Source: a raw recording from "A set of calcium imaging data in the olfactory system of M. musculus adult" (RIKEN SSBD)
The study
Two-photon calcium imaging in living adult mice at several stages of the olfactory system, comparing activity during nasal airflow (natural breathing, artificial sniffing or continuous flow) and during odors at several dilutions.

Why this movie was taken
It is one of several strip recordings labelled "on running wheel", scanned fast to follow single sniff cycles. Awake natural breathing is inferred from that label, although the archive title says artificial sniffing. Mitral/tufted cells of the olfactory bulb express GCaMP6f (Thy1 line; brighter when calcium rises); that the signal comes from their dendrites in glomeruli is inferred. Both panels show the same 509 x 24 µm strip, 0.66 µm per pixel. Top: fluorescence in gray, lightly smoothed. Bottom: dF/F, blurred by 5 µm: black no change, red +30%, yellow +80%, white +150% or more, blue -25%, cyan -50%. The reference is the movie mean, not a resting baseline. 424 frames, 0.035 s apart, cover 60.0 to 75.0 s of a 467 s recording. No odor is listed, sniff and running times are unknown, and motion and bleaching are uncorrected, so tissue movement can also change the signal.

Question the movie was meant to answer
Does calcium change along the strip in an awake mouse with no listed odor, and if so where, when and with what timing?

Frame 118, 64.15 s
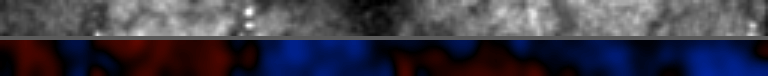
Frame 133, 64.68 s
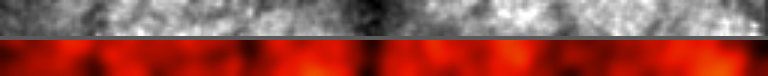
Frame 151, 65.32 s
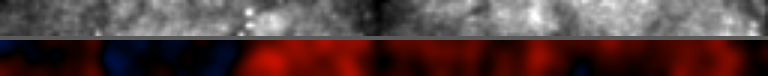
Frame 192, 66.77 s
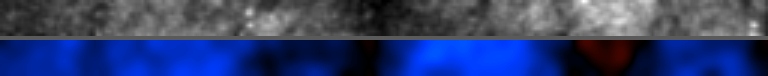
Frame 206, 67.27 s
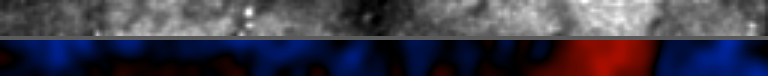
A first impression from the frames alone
Two separated territories stay active for about a second after the strongest shared bout. Frames: at 65.32-66.6 s these two territories stay raised while neuropil before the puncta is near or below its mean. The far end also drops near or below its mean by 65.57 s. Neuropil between the two is weaker at 65.57 and 66.42 s. Both pulse on the shared beat, and the 57 µm territory shows a bright, sharp-edged outline. The pairing does not recur: at 67.27 s only the 57 µm territory is raised, and at 68.12 s only the other stretch. Inference: selective, repeatedly paced activity in a few glomeruli resembles a brief sniff-locked odor response, perhaps to a stray or self-produced odor. Lasting intraglomerular excitation, or slower local inhibition elsewhere, could also produce it.

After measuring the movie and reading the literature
Two brain patches outlast a burst; link unproven
In an awake mouse given no listed smell, two separate patches of the smell-processing brain area (probably glomeruli) stayed brighter than most of their neighbours for about 1.3 seconds, but this was seen once in four short recordings, they began and ended at different times, and chance overlap of two ordinary episodes cannot be ruled out.

Whether the two territories were driven together cannot be decided from this recording: there is one event, in one of four movies, and no odor, sniff or depth trace.

The mouse's olfactory bulb shows two kinds of activity here: surges shared by nearly all territories, with a 4-5 Hz ripple, and episodes confined to one territory. The first reader picked a moment, just after a large shared surge, when two territories were up and their neighbours mostly were not.

That moment is real. At 65.3-66.6 s the stretch between puncta and gap averaged +11% and the 57 µm territory +14%, against -1% and -2% before the puncta and at the far end, and about +5% between the pair. Both excesses survive regression on lateral shift and puncta brightness. Axial movement is untested.

The wording needs correcting. The 57 µm territory did not stay active: it fell slightly below its mean near 65.5 s, restarted at about 65.7 s, and peaked after the described window. Only the other stretch carried on from the surge. Their selective epochs, 64.9-66.8 s and 65.5-67.9 s, overlap without sharing start or end.

Is the pairing meaningful? Solo epochs occur in all four movies, 10 to 12 each. Long pairing occurs only here: 1.24 s, against no overlap of 0.3 s in the other three, or at most 0.49 s at a looser threshold. With any pair allowed, chance gives p=0.05-0.10 over 1.0-1.6 s and p=0.0016 over 0.6 s, and p=0.11 for overlap duration. Joint events added as a control reached only p=0.02-0.04, so this test cannot separate coincidence from a common cause well. Outside the episode the two residuals are nearly unrelated (r 0.13).

I lean to coincidence of two selective episodes (about 45%) over a common cause (35%), mainly because of the stagger; this is inference. Slow persistence partly fits the first stretch but not the second. Inhibition of everything else fits poorly, since the other territories stay near their means.

The ingredients are known. Awake mitral/tufted glomerular signals contain a global sniff-driven component, whose subtraction exposes glomerulus-specific responses (PMC3610170), and awake glomeruli have ongoing activity driven by several sources (PMC13116878). I did not find this staggered pair in print; the probable source paper could not be opened. What would decide it is a search of the remaining 452 s for the same pair, then recordings with odor, sniff and depth monitoring.

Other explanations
1. A common cause, such as a stray or self-produced odor or a shared central input (35%, odor about 20% of it). For: joint strength at 0.6 s (p 0.0016) and the absence of a comparable pair in 3 of 3 other movies; rides on the shared beat. Against: staggered onset and offset, a single event, no odor or sniff record. Different glomerular latencies could reconcile the stagger.

2. Slow local persistence after the shared bout (10%; plausible for C alone). For: C begins during the bout and decays; a memory term fitted outside the episode raises C's R2 from 0.74 to 0.84. Against: it lowers C's window residual only from 0.133 to 0.100 and raises E's from 0.166 to 0.233. A 3-s memory does absorb C (to 0.015) and half of E (0.134 to 0.069), but that fit included the episode. E fell below its mean before rising.

3. Local inhibition of the other territories (5%). For: the reference is the movie mean. Against: A, B and G sit close to their own means while C and E are clearly above.

4. Movement, focus or hemodynamics (5%). For: all territories correlate with puncta brightness (0.25-0.78), and the C+E contrast weakly with x-shift. Against: opposite signs in neighbours, and survival of the regression. Axial motion is not excluded.

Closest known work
Nearest: PMC3610170 (opened in passages). Awake and anesthetized mouse mitral/tufted calcium imaging. Same: shared sniff-locked modulation, and glomerulus-specific activity exposed by subtracting the global signal; its schematic treats unpredictable odors this way. Differs: delivered odors and measured sniffing. Left as new: only one staggered, roughly 1.3-s two-territory episode without a listed odor.

PMC13116878 (opened in passages). Awake glomeruli have glomerulus-specific basal activity, driven by endogenous and airflow-evoked sensory firing, cholinergic input and, slightly, ambient odor. Differs: mainly slow stable maps (fluctuations noted at about 8 Hz sampling), another indicator, mixed cell elements.

PMC7378796 (opened in passages). Sniff-locked glomerular sensory-axon calcium in most awake glomeruli. Could explain a shared beat; sniff averages do not address second-long selective episodes.

PMC8127944 (opened in passages). Thy1-GCaMP6f mitral/tufted glomeruli following odor plumes in head-fixed mice. Same cells and sensor; odor measured.

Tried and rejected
Repeated frames, decoding error and lateral motion as the cause: rejected.
Shared exponential memory: rejected for E, partial for C.
A stable C-E pair: not supported (residual r 0.13 outside).
A long paired pattern in other movies: none.
My own errors: checks applied the Fig_4 and Fig_2 territory borders to the wrong movies, so their results for those two are discarded; a check replaces them. A check also left out small shifts, as did the C-E test in a check.
Excerpting and averaging: only 15 s of 467 s is shown, so how often the pair occurs is unknown. Subtracting the movie mean or the other territories can create relative excesses, but the unsubtracted dF/F also shows C and E high with B and G flat. Optical section thickness could mix depths. An E-G antagonism (r -0.54 outside) may come from the shared-mean subtraction and is not claimed.

